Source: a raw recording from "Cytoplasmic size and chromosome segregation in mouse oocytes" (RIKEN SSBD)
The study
The authors artificially decrease or enlarge the cytoplasm of mouse oocytes, film controls alongside, and test whether cytoplasmic size affects the acentrosomal spindle and chromosome segregation in meiosis I.

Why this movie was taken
It is one of many recordings made to compare oocytes of different cytoplasmic size. Whether this oocyte was halved, doubled or a control was not recorded, nor was the stage at the first frame. Left: confocal fluorescence, a maximum projection of 11 planes 4 µm apart, so depth is lost. Markers are not named in the archive: green (EGFP) is probably spindle microtubules and magenta (mCherry) probably chromosomes, both inferred. Right: transmitted light, middle plane only. The field is 53 µm wide (0.119 µm per pixel in the raw data), so the whole cell may not be visible. There are 200 frames about 5.04 min apart, from 0 to 1003 min; 25 are missing and black. Jumps of the whole field are probably the microscope re-centring. Images are smoothed, gamma 0.8, with fixed contrast per channel; bleaching is uncorrected.

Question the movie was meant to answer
How do the spindle and chromosomes behave over time in an oocyte, and does this depend on the size of its cytoplasm?

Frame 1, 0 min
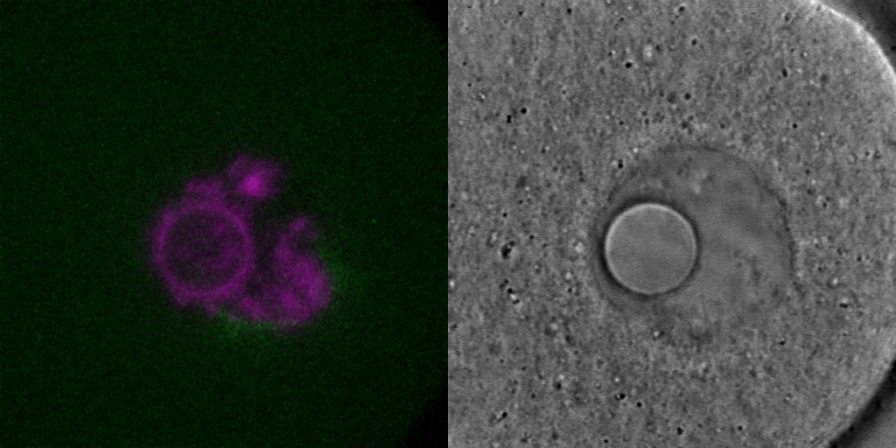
This mouse oocyte is still at, or very near the end of, prophase I arrest, with its germinal vesicle (the large oocyte nucleus) intact. In transmitted light, a smooth nucleus about 22 µm across excludes the granular cytoplasm and holds one round nucleolus of about 11 µm. The probable chromosome marker rings the nucleolus, the "surrounded nucleolus" arrangement that in other work marks fully grown, transcriptionally quiet oocytes competent to mature. More chromatin lies in diffuse clumps elsewhere in the nucleus, not yet resolved into separate bivalents. The presumed microtubule marker is dim throughout the cytoplasm and darker within the nucleus, as expected if the envelope still excludes it. Its faint crescent along one side of the nucleus is probably microtubules around organizing centres gathering there.

Normally, Cdk1 activation dissolves the envelope, chromosomes condense, and a spindle assembles without centrioles from many organizing centres and chromatin-driven nucleation. Kinetochores then attach and align the bivalents, the spindle moves to the cortex, and homologues separate into egg and polar body. The experiment asks whether cytoplasmic volume, by changing the supply or dilution of spindle and checkpoint factors, alters this. The oocyte extends beyond the field, so its size cannot be judged here.

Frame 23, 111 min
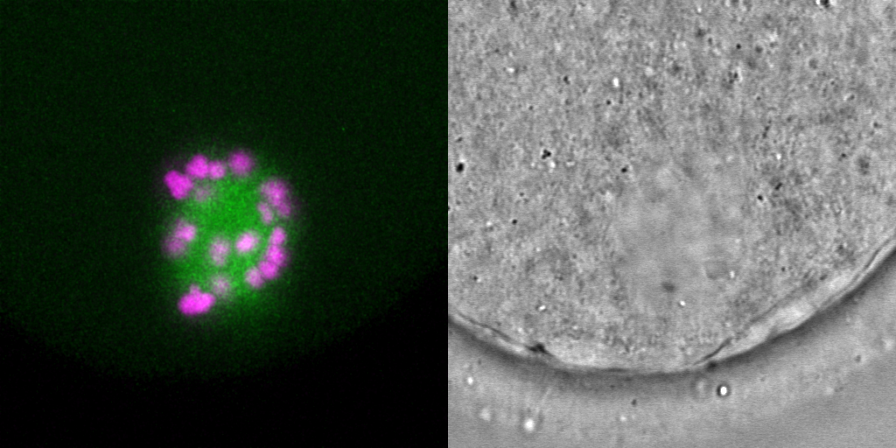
The oocyte has resumed meiosis and is in early prometaphase I, building its spindle from the inside out. The germinal vesicle is still intact at 30 min and gone by 40 min, so envelope and nucleolus disassemble within 10 min. The chromatin then condenses, and by 55 min forms a compact cluster about 13 µm across.

From about 50 min the presumed microtubule marker brightens within and around the cluster, and it keeps rising as the chromosomes spread out after 71 min. At 111 min distinct bodies, probably the bivalents, mostly outline a microtubule mass roughly 15 by 19 µm, with no clear poles or metaphase plate. In other mouse oocytes, chromosomes are likewise carried to the surface of a growing microtubule ball before bipolarity, through chromatin-driven (Ran-dependent) nucleation and chromosome-arm motor forces. Similar forces probably act here. Those near the middle may lie on its upper or lower surface, flattened by projection.

In transmitted light, the spindle region excludes granular organelles.

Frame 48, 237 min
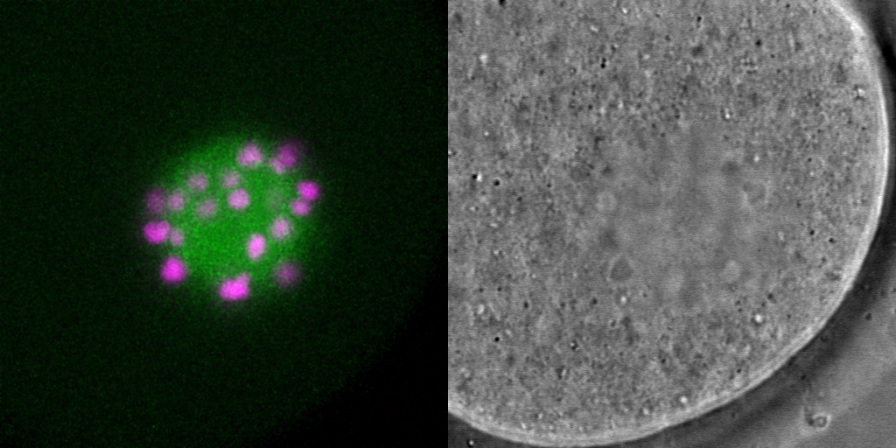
The oocyte stays in prometaphase I, and its microtubule ball becomes larger and rounder without yet forming a bipolar spindle. The ball is elongated at 131 min, rounds up between 151 and 171 min, and at 237 min is about 20 µm across with its chromosomes. The bivalents spread over it: clusters loosen into about 18 distinguishable bodies, consistent with the mouse's 20 if some overlap in projection.

Bivalents keep changing neighbours from frame to frame but form no plate, so they probably still lack stable, opposed kinetochore attachments. In other mouse oocytes, kinesin-5 and sorting of organizing centres gradually make such a ball bipolar. Here, one side of microtubules has few bivalents at 237 min, perhaps an early pole, but this is not yet persistent.

The gap between spindle and nearest visible cortex widens from roughly 7 to 11 µm, which hints at inward movement, though oocyte rotation could contribute. Cortical migration has not begun.

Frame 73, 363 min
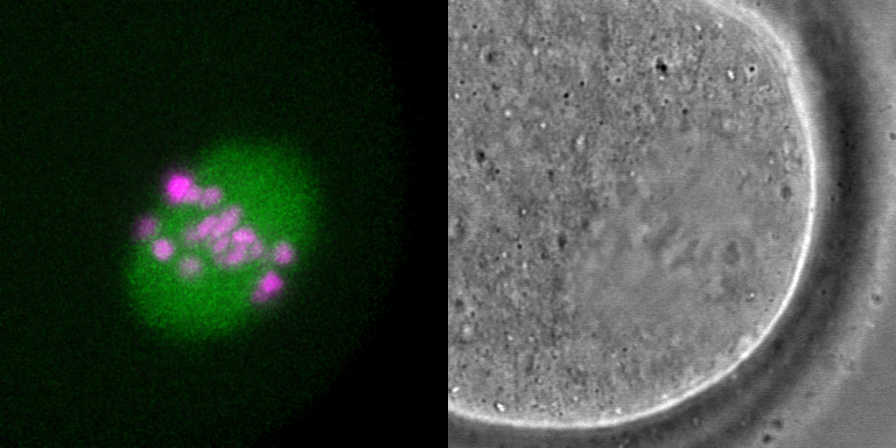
The oocyte makes its spindle bipolar and starts aligning its bivalents. At 277 min they form a ring around the microtubules, resembling the "prometaphase belt" of other mouse oocytes [PMC12457643] seen end-on. By 302 min microtubules extend past the ring, and by 323 min the spindle is a barrel with the bivalents in a broad belt across its middle. The barrel now measures about 26 by 18 µm, with blunt poles typical of spindles without centrosomes. The change looks abrupt partly because the axis may have tilted into view, so bipolarity could have begun earlier, hidden by the projection.

The belt then narrows as bivalents move inward, probably through chromosome-arm motors and new kinetochore attachments. Several stay off the equator at 363 min, so this is late prometaphase.

The gap to the nearest cortex falls to about 5–6 µm, reversing the earlier apparent inward movement. The spindle's centre comes closer by about as much as its edge, at least 3 µm, so lengthening alone does not explain it; oocyte rotation or early migration probably contributes.

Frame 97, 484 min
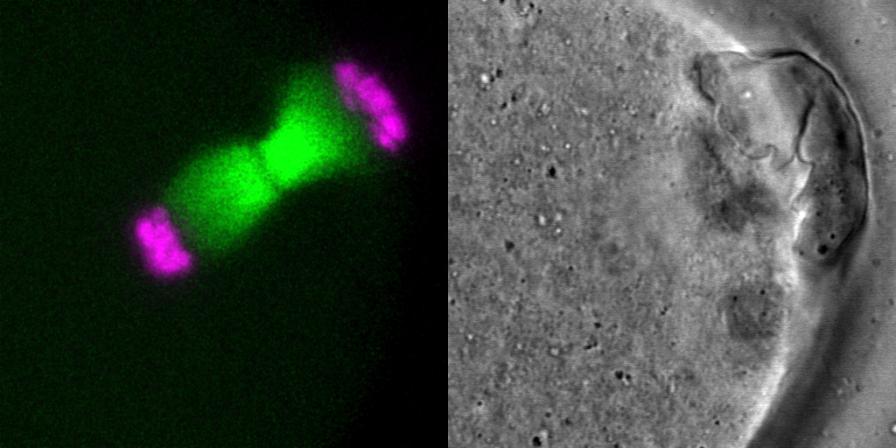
The oocyte completes alignment, segregates its homologues and begins extruding the first polar body. Bivalents join the belt by about 383 min and tighten into a plate by 403 min, with one or two still straying slightly until about 418 min; a single band remains at 449 min, so kinetochores have probably bi-oriented. At 454 min the bivalents stretch along the axis, and the two sets are already 16 µm apart at 459 min and 25 µm at 464 min. This fits checkpoint silencing and APC/C-driven cleavage of securin, cyclin B and arm cohesin. No laggard is visible, but one small, dim chromatin body lies about 7 µm poleward of the rest at 454 min and runs ahead of what becomes the outer set until 464 min. It could be a chromosome that separated early, or a fragment.

The spindle lies roughly parallel to the visible cortex, about 6 µm away, until anaphase. At 464 min the cortex bulges on both sides of a furrow beside it, probably a response to Ran-GTP around each chromosome set. By 484 min the spindle points outward, with one set inside a single main protrusion. In mouse anaphase II, furrow ingression and attraction of each set to the cortex likewise make a parallel spindle rotate [PMC8448345].

The sets are now compact and about 30 µm apart, consistent with anaphase B. The midzone narrows to a bright waist with a faint dark line; ring closure is unconfirmed.

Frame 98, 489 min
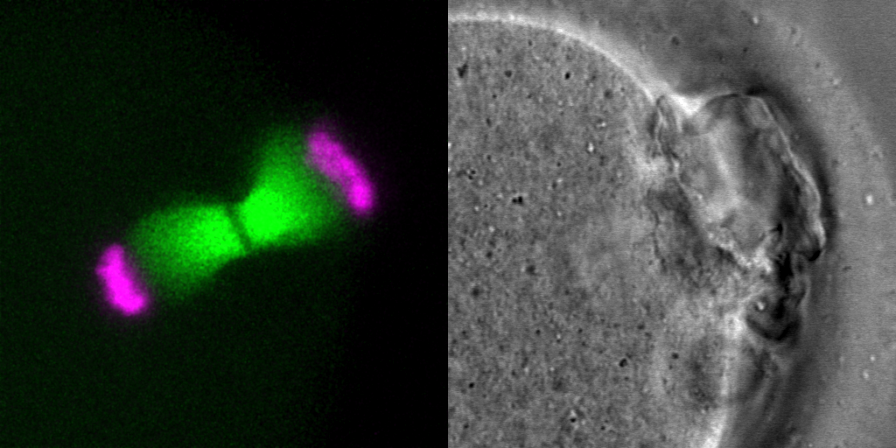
The oocyte has finished pulling the homologues apart and is now organizing the central spindle for cytokinesis. The two sets remain about 29 µm apart, so anaphase B elongation has probably paused or ended. The main change is at the midzone, where the faint dark line becomes a sharp gap cut straight across the microtubules. In other dividing cells, antiparallel microtubules overlap here, bundled by PRC1 and kinesins in a protein-dense band that can exclude microtubule markers. The gap therefore probably marks overlap, not severed microtubules. The waist is still about 6 µm wide, perhaps 1 µm less than 5 min earlier, so this is a broad central spindle and ring ingression is only beginning to compact it.

The protrusion holding the outer chromosome set changes from a smooth dome to a crumpled, folded surface, while the visible oocyte cortex away from it stays smooth. Local actomyosin contraction and membrane blebbing probably remodel the nascent polar body, though a focus shift could exaggerate the folds.

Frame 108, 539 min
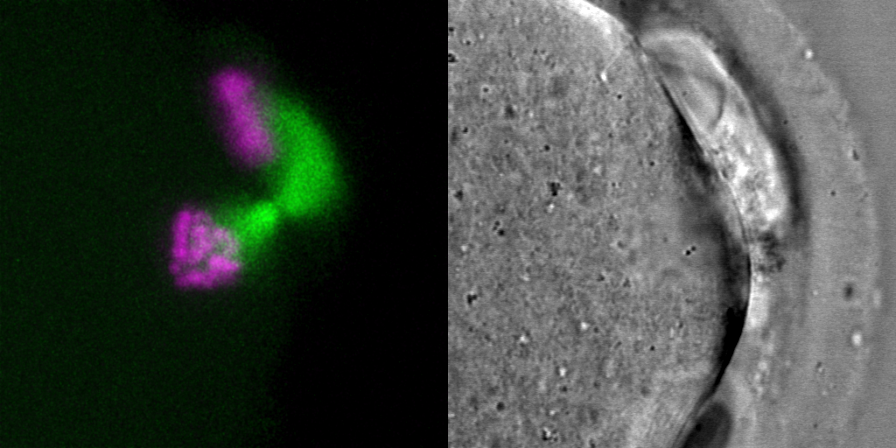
The oocyte is closing cytokinesis and reshaping its first polar body. The microtubule waist narrows steadily from about 6 to 2 µm, and its dark overlap gap shrinks until it is no longer clearly resolved. A contractile ring is probably compacting the central spindle into a midbody. In transmitted light, a smooth oocyte border now separates the polar body from the cytoplasm, but a microtubule bridge persists, so abscission is unproven.

The polar body's folds persist through several frames and then smooth into a lens flattened on the oocyte, so focus alone did not create them; cortical contraction probably relaxes. From about 499 min a separate rounded body, with no visible chromatin or microtubules, sits on the oocyte surface beyond the furrow, possibly a remnant of the second anaphase bulge. The polar body's chromosomes swing around until the spindle is sharply bent at the waist. The sets therefore appear only about 16 µm apart, which reflects bending and tilt along the optical axis rather than failed segregation.

The oocyte's set turns face-on, resolving into distinct condensed chromosomes. Microtubules near it thin, probably as the anaphase spindle disassembles, though tilt exaggerates this. No nucleus or second spindle is evident.

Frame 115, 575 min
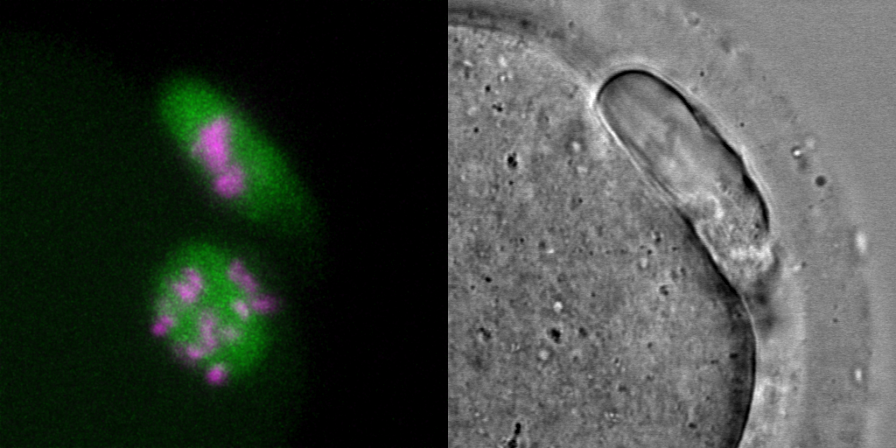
The oocyte dismantles its anaphase spindle and enters meiosis II without rebuilding a nucleus. The microtubule bridge to the polar body thins at 544 min, fades at 549 min and is gone by 565 min, supporting the earlier inference of spindle disassembly. Abscission remains unproven, since a narrow cytoplasmic link could persist without microtubules.

Meanwhile, the oocyte's chromosomes, probably dyads, open from a compact disc into a ring. New microtubules fill it from about 549 min, then grow into a ball about 14–16 µm across, with separate chromosomes scattered over it by 575 min. This resembles the meiosis I ball, so chromatin-driven nucleation probably acts again as Cdk1 activity recovers. No poles or plate are evident.

In the polar body, the microtubule marker spreads and dims until it fills the whole lens, probably as its half-spindle depolymerizes. Its chromosomes stay condensed, but their bar shortens and becomes lumpy, partly perhaps through rotation. The polar body thus shows no comparable new spindle.

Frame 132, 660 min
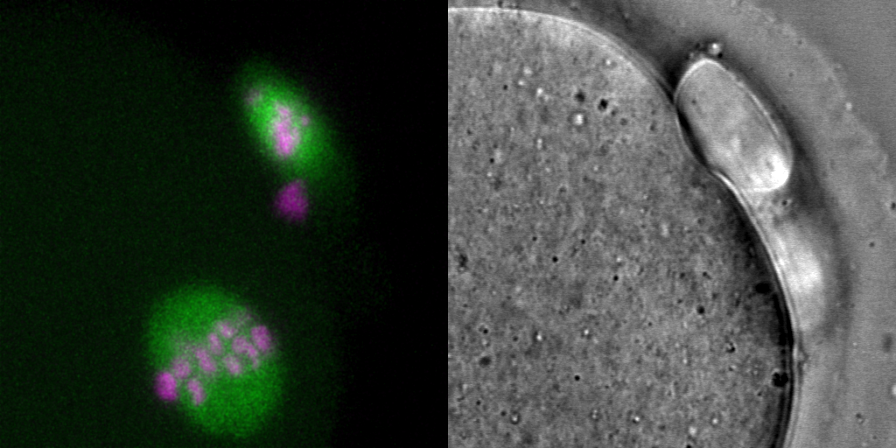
The oocyte makes its meiosis II spindle bipolar and gathers its chromosomes toward the equator. Through 645 min separate chromosomes, probably dyads, remain spread over the microtubule ball. By 655–660 min they form a belt about 5–6 µm wide across a barrel of roughly 19 by 14 µm, with blunt microtubule ends on both sides. About 105 min have passed since microtubules reappeared, roughly half the time in meiosis I. Rotation may have brought the axis into view, so bipolarity could be earlier. The belt is still loose, so this is late prometaphase II; stable bi-orientation is unproven.

The polar body shortens from about 22 to 16 µm and sheds a small vesicle from one end. Part of its chromatin separates between 585 and 590 min and persists as a smooth mass without microtubule signal. Microtubules concentrate around the main chromatin from about 605 min, probably through local nucleation, but no clear poles form. The second rounded body beside the polar body is probably not a new fragment of it: it enters view farther along the oocyte surface at 610 min and drifts roughly 20 µm to reach the polar body by 645 min. It may be the body left beside the furrow during cytokinesis.

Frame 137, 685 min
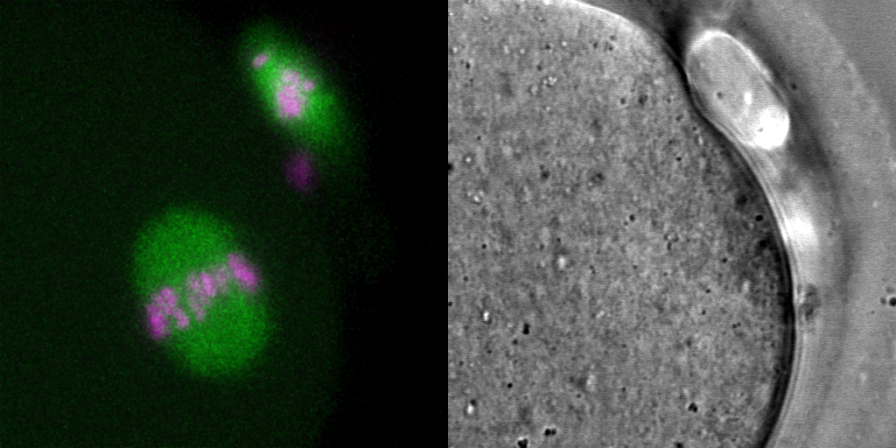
The oocyte is bringing its meiosis II chromosomes into alignment, and its spindle is approaching metaphase. Tightening is not steady: the belt loosens to about 7–8 µm at 665–675 min, with individual chromosomes spread apart, then narrows to about 4–5 µm at 680–685 min. Kinetochore attachments and chromosome-arm forces probably pull the dyads inward, but a belt tilting to edge-on would narrow the same way. The thicker groups at the plate's edges also fit a ring of chromosomes around the spindle, seen side-on.

The spindle now measures about 22 by 15 µm, longer than at 660 min, from elongation, tilt or both. It lies roughly parallel to the visible cortex, with broad poles. No sister separation is visible. In other mouse oocytes, Emi2 then inhibits APC/C and arrests the cell at metaphase II; this interval is too short to test that.

The polar body keeps microtubules around its clustered chromosomes, with one small piece apart and no plate, so it still shows no comparable organized spindle.

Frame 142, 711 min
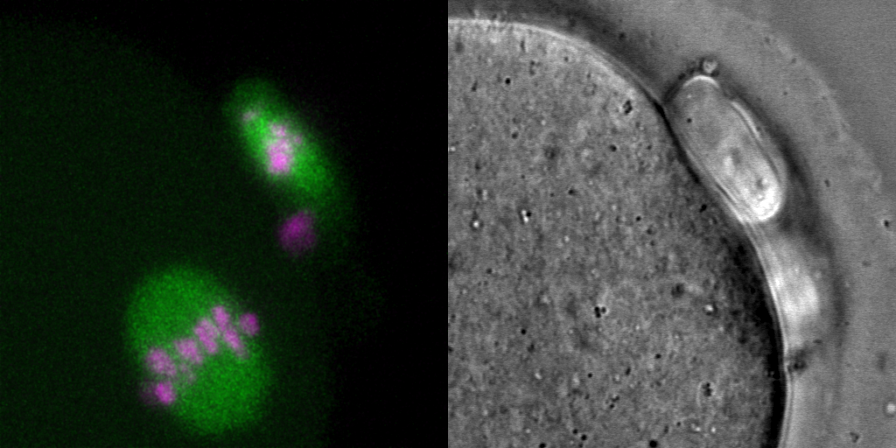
The oocyte holds its meiosis II spindle bipolar, with chromosomes still around the equator and no anaphase. The belt opens at 691–696 min into two rows with a gap between them, then closes to a single uneven band by 701–711 min. The rows are probably the near and far sides of a chromosome ring around the spindle, brought into view by tilting. Separated sisters would not be expected to rejoin, so this is not segregation. This favours tilt over real loosening and tightening in the previous interval, though small chromosome oscillations could contribute. Full metaphase II alignment remains unproven.

The spindle stays about 20–22 µm long and 7–8 µm from the visible cortex, so it shows no clear elongation or migration.

The polar body's chromatin remains clustered among diffuse microtubules. The separate chromatin mass fades at 696 min but returns at 701 min, as the focus shifts, so it was not degraded.

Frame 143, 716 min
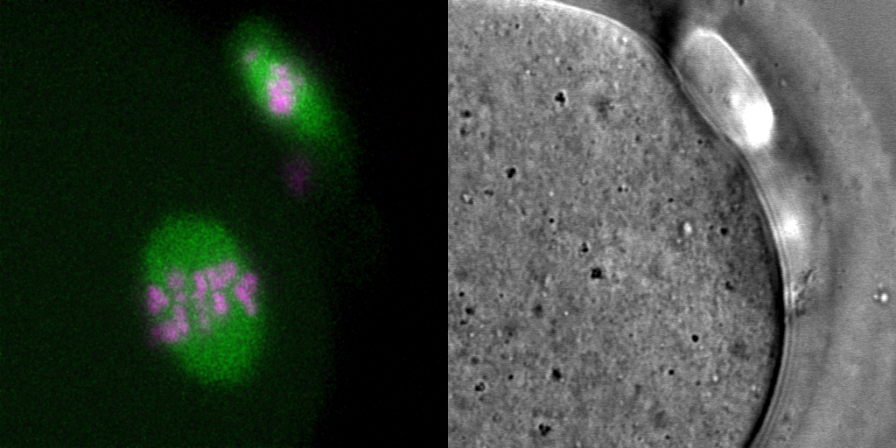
The oocyte keeps its meiosis II spindle bipolar, and its chromosomes, probably dyads, remain around the equator without a clear anaphase. Within 5 min the uneven band opens again into a belt about 8 µm wide, with individual bodies resolved in two loose, overlapping rows. The band also turns slightly relative to the cortex, while the spindle stays about 21 µm long and 7–8 µm from it. This second opening without spindle elongation again fits a chromosome ring rocking in and out of side view. Oscillating dyads or incomplete alignment could add to the spread, so a stable metaphase II plate is still unproven. The rows have no empty midzone between them, which argues against sister separation.

The polar body's main chromatin stays clustered among diffuse microtubules, with one small piece still apart. The separate chromatin mass dims again as the focal level changes in transmitted light, so it has probably moved toward the edge of the imaged depth rather than degraded.

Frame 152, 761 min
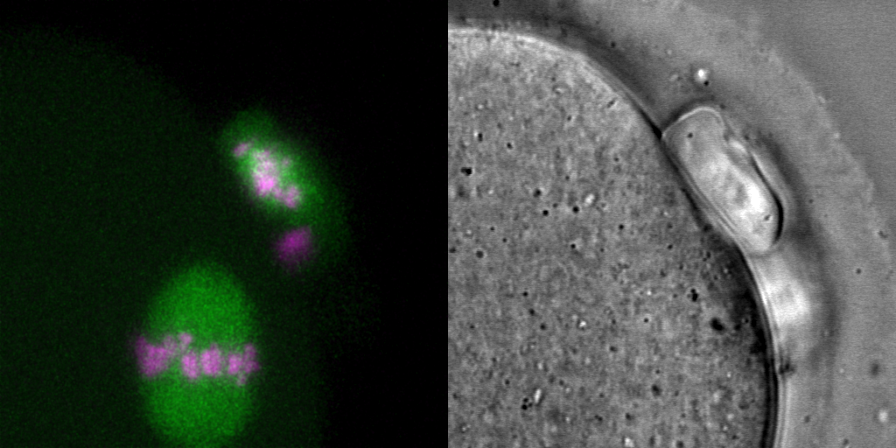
The oocyte turns its meiosis II spindle and draws its chromosomes, probably dyads, into a more persistent plate, so it may have reached metaphase II or be very close to it. Between 716 and 726 min spindle and belt swing together by about 25°, leaving the axis nearly parallel to the neighbouring cortex, about 8 µm away; the polar body keeps its orientation. The two loose rows merge by 731 min, widen slightly at times, and otherwise stay a single band about 4–5 µm wide through 761 min. Holding this shape for about 25 min while the focal level shifts fits real alignment by balanced kinetochore pulling and chromosome-arm forces. However, the turn could also have brought a chromosome ring edge-on. The spindle lengthens modestly, from about 20 to 22–23 µm, or simply lies flatter. No sisters separate, as expected before or during metaphase II arrest.

In the polar body, microtubules concentrate around the chromatin, which spreads into several clumps by 761 min without forming a plate. The separate chromatin mass comes and goes with focus, supporting its position near the edge of the imaged depth.

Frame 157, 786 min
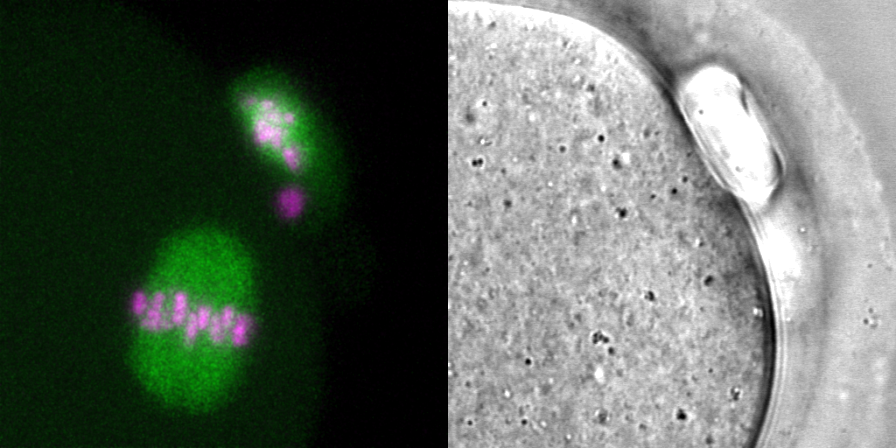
The oocyte holds its meiosis II spindle at metaphase, or very near it, with no sister separation. Chromosomes, probably dyads, have now formed one equatorial band for about 55 min, strengthening the case for stable alignment. In other mouse oocytes, Emi2 holds APC/C inactive at this stage, but an unchanged plate cannot distinguish this arrest from a checkpoint delay.

The plate turns by roughly 20° up to 781 min, then partly back. The spindle axis leans in a similar direction, so the whole spindle probably rocks slightly. More individual bodies become resolved, many as short rods along the spindle axis. This fits dyads stretched by opposed kinetochore pulling, though a changed viewing angle could also separate them. The spindle stays about 22 by 15 µm and about 8 µm from the visible cortex, showing no elongation or migration.

The polar body's chromatin remains clumped among microtubules without a plate. The separate mass now stays visible throughout, so it has not been degraded.

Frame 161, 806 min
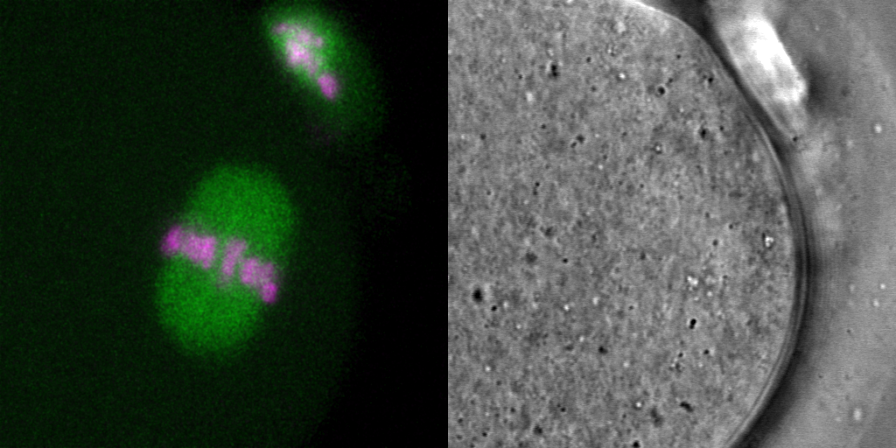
The oocyte keeps its meiosis II spindle in a metaphase-like state. Its chromosomes, probably dyads, have now held one equatorial band for about 75 min without sisters separating. This fits metaphase II arrest, though still does not prove it. The band stays about 4–5 µm wide; individual rods merge into a few clumps with gaps between them by 806 min, probably through changed overlap in projection rather than lost alignment.

The plate turns about 10° between 791 and 801 min and then holds, with the spindle axis leaning the same way. The whole spindle therefore probably rocks again, bringing the end nearer the polar body perhaps 2 µm closer to the cortex. Cytoplasmic flow or cortical actin could move it, but oocyte rotation could look similar. The spindle remains about 22–23 µm long, so there is no anaphase elongation.

The polar body's chromatin stays clumped among microtubules. The separate mass almost vanishes by 806 min as the focal level shifts, so it probably left the imaged depth rather than degraded.

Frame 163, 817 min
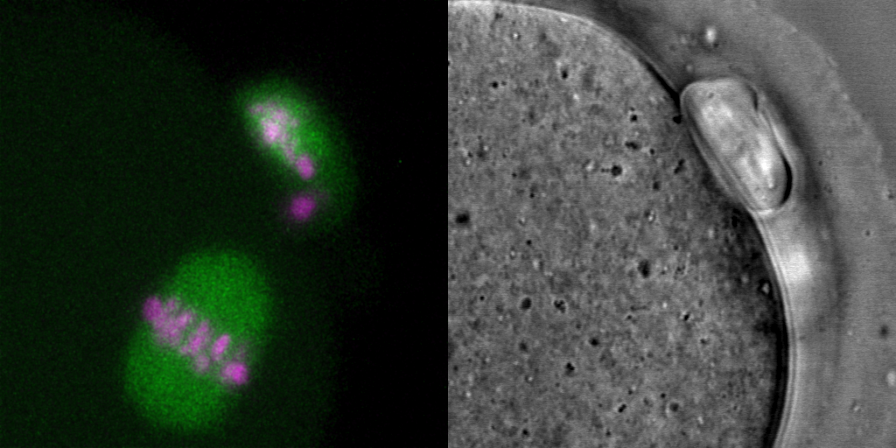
The oocyte keeps its meiosis II spindle in a metaphase-like state, now with one equatorial chromosome band for about 85 min and no sister separation. The chromosomes, probably dyads, spread to about 6 µm at 811 min, then draw back to about 5 µm as a row of separate rods, several lying along the spindle axis. Because the previous clumps reopen into rods while the focal level shifts, their merging was probably overlap, as suggested, though small chromosome oscillations could contribute. The plate turns roughly another 10° in the same direction, and the spindle axis appears to follow, so the whole spindle probably rocks or the oocyte rotates slightly. The spindle stays about 22 µm long and 7–8 µm from the cortex, without anaphase elongation or migration.

The separate chromatin mass returns by 811 min, confirming that it was not degraded. It overlaps the end of the polar body in projection, so which compartment holds it is uncertain. The polar body's main chromatin remains clumped among microtubules without a plate.

